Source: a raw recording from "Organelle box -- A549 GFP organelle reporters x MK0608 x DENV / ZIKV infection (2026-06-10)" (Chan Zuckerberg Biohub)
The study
Live A549 human lung adenocarcinoma cells carry one GFP organelle marker and one mCherry virus reporter per well. Wells combine no infection, dengue or Zika virus with MK-0608, an inhibitor of viral genome replication, or its solvent DMSO.

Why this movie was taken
It is one field of the uninfected, DMSO (vehicle) well 011, a control for the MK-0608 and dengue wells filmed with the same marker. Top left: GFP-SEC61B (endoplasmic reticulum). Top right: label-free phase, one plane. Bottom left: mCherry reporter pAL40, a dengue infection sensor; from general knowledge, such sensors are anchored in the endoplasmic reticulum and move into the nucleus once cut by the viral protease. Bottom right: merge, GFP green, mCherry magenta. Only 4 frames, at 0, 6, 12 and 18 h after the first; cells can move, divide or detach unseen between them. Spinning-disk confocal, 0.352 µm per pixel. GFP is a maximum projection that may not span the full cell depth. Fluorescence is shown with gamma 0.7 at fixed contrast; the brightest parts can saturate. Bleaching, drift and focus are uncorrected. The field was not chosen for what it shows and may be uneventful.

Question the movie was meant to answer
Without virus or drug, how do the cells, the endoplasmic reticulum marker and the sensor look, and does anything change over 18 h?

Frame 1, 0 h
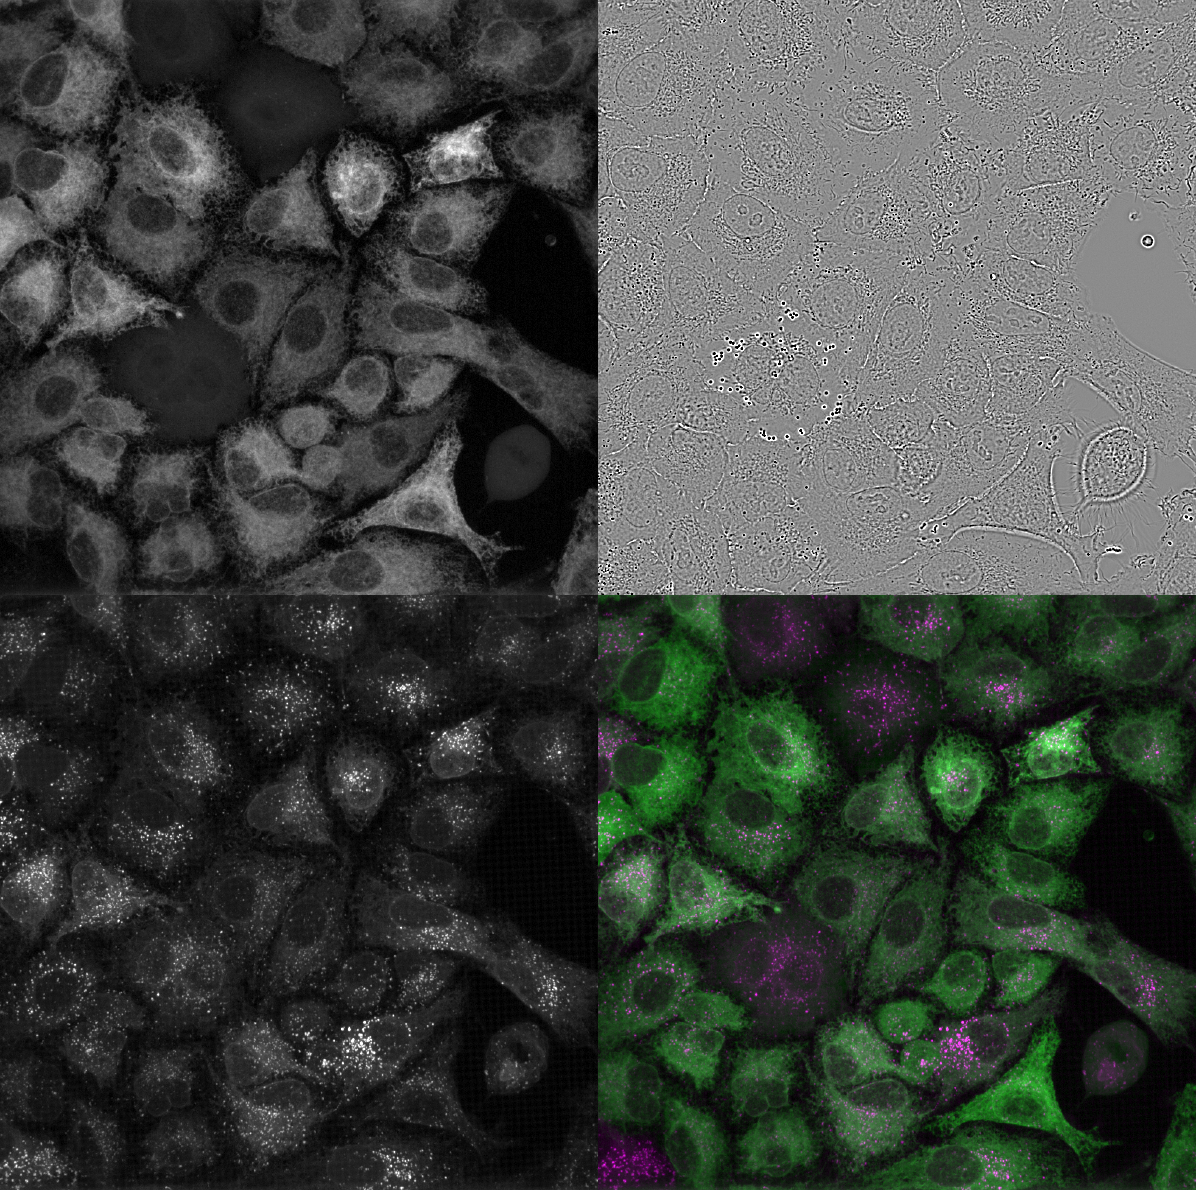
These A549 cells form a nearly confluent, uninfected epithelial sheet that is still proliferating into a cell-free gap, which elongated cells bridge. SEC61B is a small tail-anchored subunit of the translocon, the channel that passes new proteins into the endoplasmic reticulum (ER). GFP-SEC61B therefore traces the whole ER: dense sheets around each nucleus, a thin rim at the nuclear envelope, and a lacy network toward the cell edge. Expression varies widely, and a few large cells carry almost no marker, probably because they lost or silenced it.

Dengue replicates on ER membranes, and its protease would cut the ER-anchored sensor and send mCherry into the nucleus. Here sensor haze in interphase nuclei is about 0.8 of that in the perinuclear ER, as expected without protease. The sensor gives a faint ER-like haze with nuclear rims, plus bright perinuclear puncta. The puncta are probably sensor in lysosomes, where mCherry resists acid (PMC3931630), though aggregates or autofluorescence could contribute.

The GFP-poor cell rounded on retraction fibres in the gap is probably in mitosis: a dark central bar excludes both signals, as a metaphase plate would. Two small, rounded neighbours deeper in the sheet look like new daughters. One GFP-poor patch, with two nuclei side by side, is loaded with refractile granules, perhaps lipid droplets or lamellar bodies.

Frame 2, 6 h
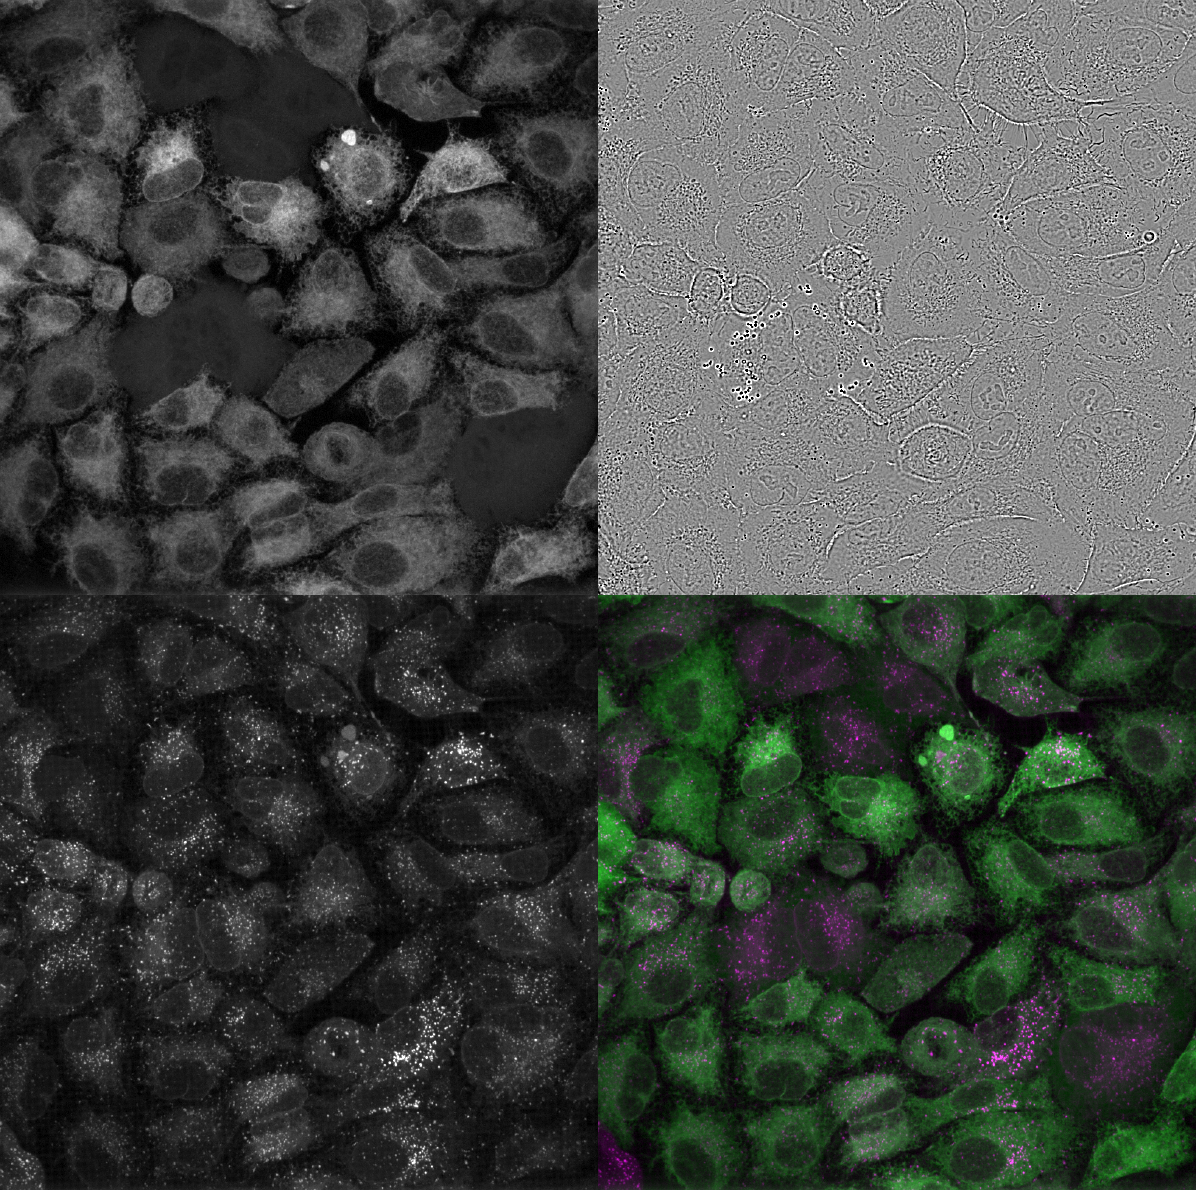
The sheet is growing and rearranging. Cells have spread and shifted into the gap, nearly closing it, while narrow spaces opened elsewhere. Where the GFP-poor cell had rounded up, a broad, flat GFP-poor cell now lies with two nuclei that share one field of sensor puncta. The rounded cell has most likely passed through mitosis and respread without completing cytokinesis, leaving a binucleate cell; two daughters with an unresolved border remain possible.

Two pairs of small, rounded neighbours beside the granule-laden patch are probably new daughters. Below it, one rounded cell has ER ringing a dark centre. Beside one new space, another gathers ER strands that converge next to a small dark void, as if around a spindle pole. Both fit mitosis, when the ER is cleared from the spindle region (PMC9066052). An elongated cell without a clear nuclear void may be in the same phase.

One strongly expressing cell now holds a large, compact SEC61B body of about 19 µm² and smaller satellites, where only a small bright spot was visible at 0 h. They may be ER stacked by excess marker, or engulfed debris. The sensor signal rises there roughly as much as SEC61B, as stacked ER would give, though bleed-through could explain it. Interphase nuclei remain sensor-poor and most puncta perinuclear, so there is still no sign of cleavage.

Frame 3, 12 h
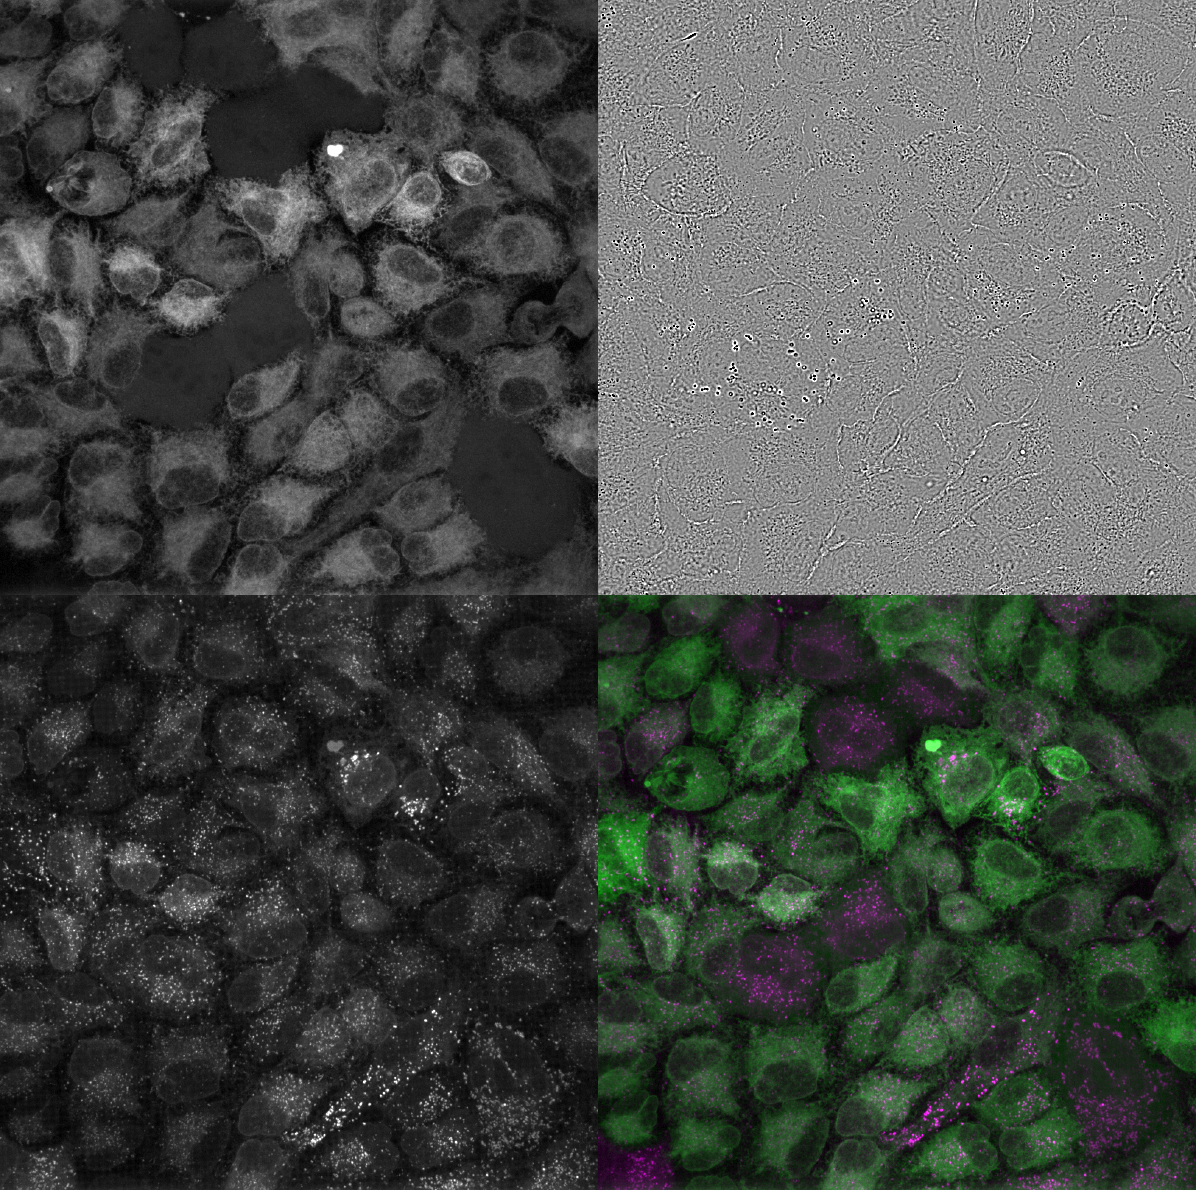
The sheet is becoming denser as cells divide, flatten and squeeze into the remaining space. One cell at the edge of the view is probably caught dividing: two rounded halves are joined by a narrow waist, each with an ER-poor zone where separating chromosomes would lie, as in late anaphase or cytokinesis.

The strongly expressing rounded pair has become two spread neighbours with similar SEC61B and sensor levels. Their ER has widened around clear nuclei, which strengthens the daughter reading. The ER-ring cell is gone from its place, where closely apposed interphase cells now lie; it probably divided between frames. A newly rounded cell has ER strands radiating into an irregular dark centre, more like mitosis than vacuolation.

In the granule-laden patch the two nuclei have moved apart and a border runs between them, so it holds two GFP-poor cells. In the broad GFP-poor cell that had rounded at 0 h, by contrast, both nuclei stay together, which fits one binucleate cell. A puncta-rich cell now stretches between neighbours, its puncta strung along its length, fitting organelles redistributing as it elongates.

In the marker-loaded cell, one lobed SEC61B body remains, about as large as the main body before (near 19 µm²). The small satellites have fused with it or been cleared. Interphase nuclei show no sensor fill, so without virus there is growth but no sign of cleavage.

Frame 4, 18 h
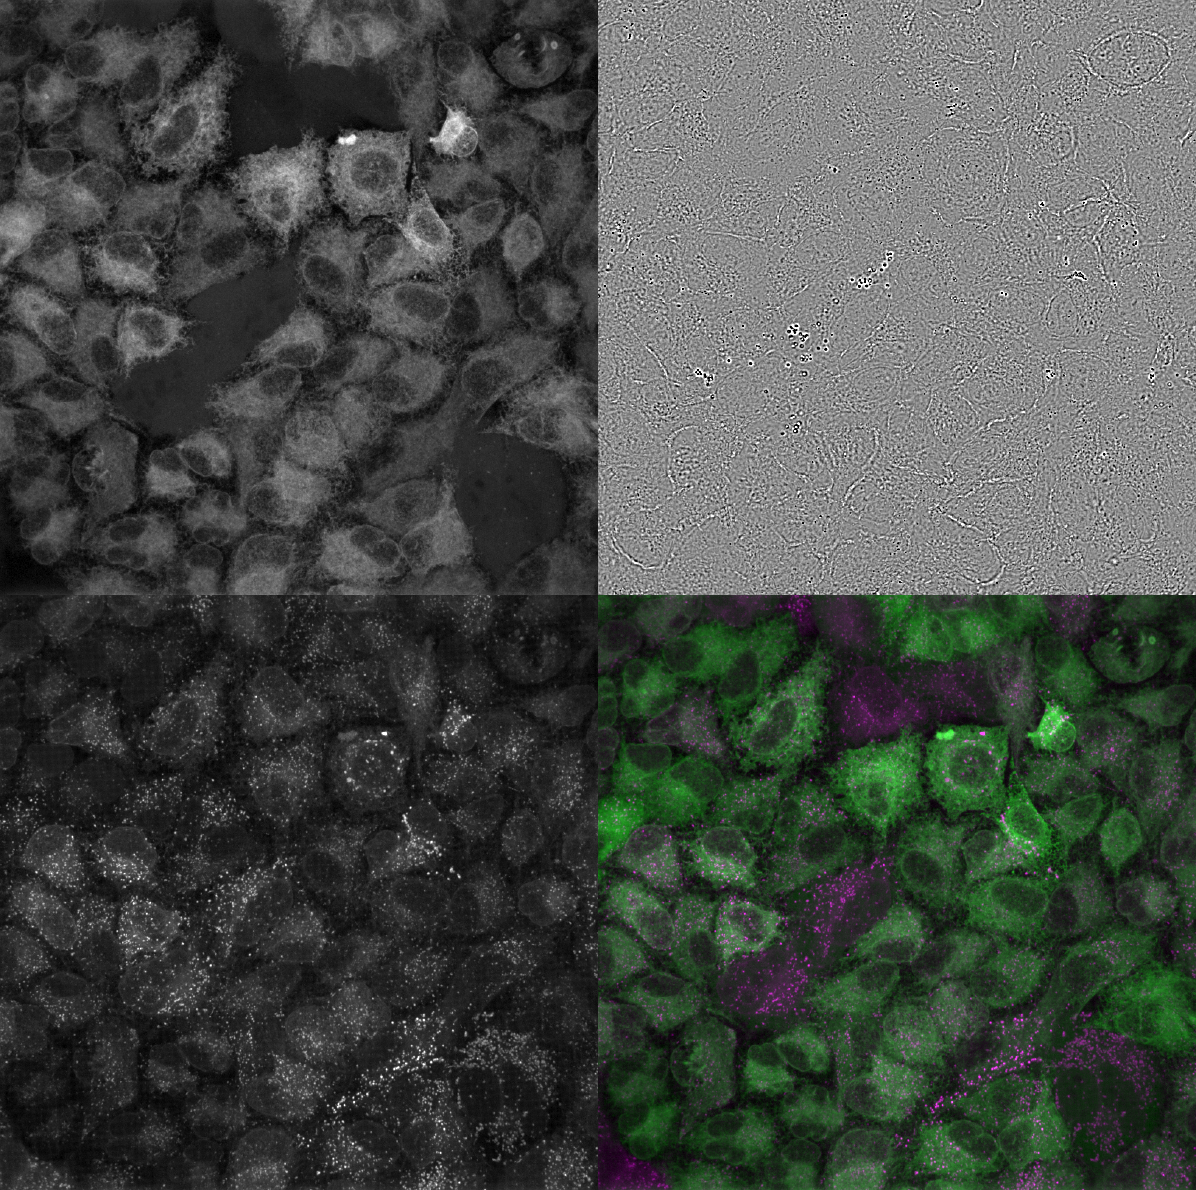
The sheet keeps cycling and packing: the field now holds roughly 80 nuclei, against about 50 at 0 h, through division and probably some inflow. The rounded cell with a dark, irregular ER void is gone, and two adjacent interphase cells with similarly low sensor and similar SEC61B levels lie in its place. That favours mitosis over vacuolation. Where the pinched cell was dividing, a compact cell with a closed, lobed nucleus now sits. A large interphase cell has meanwhile rounded up, its ER a shell around a dark bar like a metaphase plate, with bright ring-shaped ER bodies beside it. Low in the sheet, another cell has ER strands pushing into a nuclear region whose rim is only partly closed, probably early mitosis, near a small paired couple that looks like new daughters.

The two GFP-poor cells of the granule patch are being squeezed into a narrow strip. Their granules look fewer and more clumped, but fine phase detail faded across the whole field, so loss is uncertain. In the marker-loaded cell, the SEC61B body now lies flattened at the cell edge, so it persists.

Sensor puncta are about as evenly spread over the field as at 12 h. Nuclear sensor haze stays at about three-quarters of that in the perinuclear ER. Over 18 h, this control shows growth and rearrangement without evident sensor activation or widespread ER collapse, matching mock cells carrying a similar reporter, whose nuclear signal did not rise (PMC9640912).

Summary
These A549 cells form a growing epithelial sheet in which ER shape follows division, spreading and crowding. GFP-SEC61B marks the translocon and so traces the ER as perinuclear sheets, nuclear rims and a peripheral network. The mCherry sensor appears as an ER-like haze plus puncta, probably lysosomal.

At 0 h the sheet has a cell-free gap, in which a rounded GFP-poor cell appears to be in metaphase. By 6 h cells have nearly filled the gap, and a broad GFP-poor cell with two nuclei lies in its place, most simply a failed cytokinesis. Small rounded pairs and cells with cleared or converging ER suggest mitosis in every frame. At 12 h one cell at the edge of the view is probably caught in cleavage, and a rounded pair has spread into interphase neighbours. By 18 h a rounded cell with a dark ER void has been replaced by two similar cells, and another has rounded with a plate-like dark bar.

Nuclei in view rise from roughly 50 to 80, and cells become smaller and more crowded. Sensor puncta become more evenly spread over the field, mostly by 12 h.

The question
The movie answers this well for one field. In all four frames most interphase cells keep a continuous SEC61B network. Sensor haze in their nuclei stays below that of the perinuclear ER, about 0.8 at 0 h and 0.7 at 18 h. In a dengue-infected, DMSO-treated field filmed the same way, many nuclei are filled by 6 h and outshine the perinuclear region several-fold by 18 h, and SEC61B gathers into bright masses beside them. Neither happens here. What changes is density, cell shape and puncta distribution. Puncta are also present in the infected field, so they are not a sign of cleavage or of its absence.

The baseline is not uniform: marker levels vary widely, some cells nearly lack GFP, and mitotic or marker-loaded cells show altered ER without infection. Six-hour gaps could hide brief events. Without an untreated well, the movie cannot show whether DMSO itself has an effect. Uncorrected bleaching and focus leave expression trends uncertain.

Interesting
1. A compact SEC61B body in one strongly expressing cell grows from a small spot at 0 h to about 19 µm² at 6 and 12 h and lies flattened at the edge at 18 h. It could be marker-driven stacked ER or engulfed material. Persistence is fairly certain if this is one cell; identity is not. Electron microscopy, lysosome staining and photobleaching would distinguish them.

2. Sensor puncta become less clustered across the field as the sheet crowds, and a second field of this well that began with a gap does the same, while an already dense one barely changes. Smaller, closely packed cells alone could produce this, or lysosomes may move outward within cells; the lysosomal identity is a guess. LAMP1 co-imaging with segmented cells at several seeding densities would test this.

3. The GFP-poor cell that was in apparent metaphase at 0 h shows two adjoining nuclei from 6 h to 18 h. Binucleation after failed cytokinesis is likely, but a tight daughter pair is possible. A membrane dye and frames every few minutes would settle it.

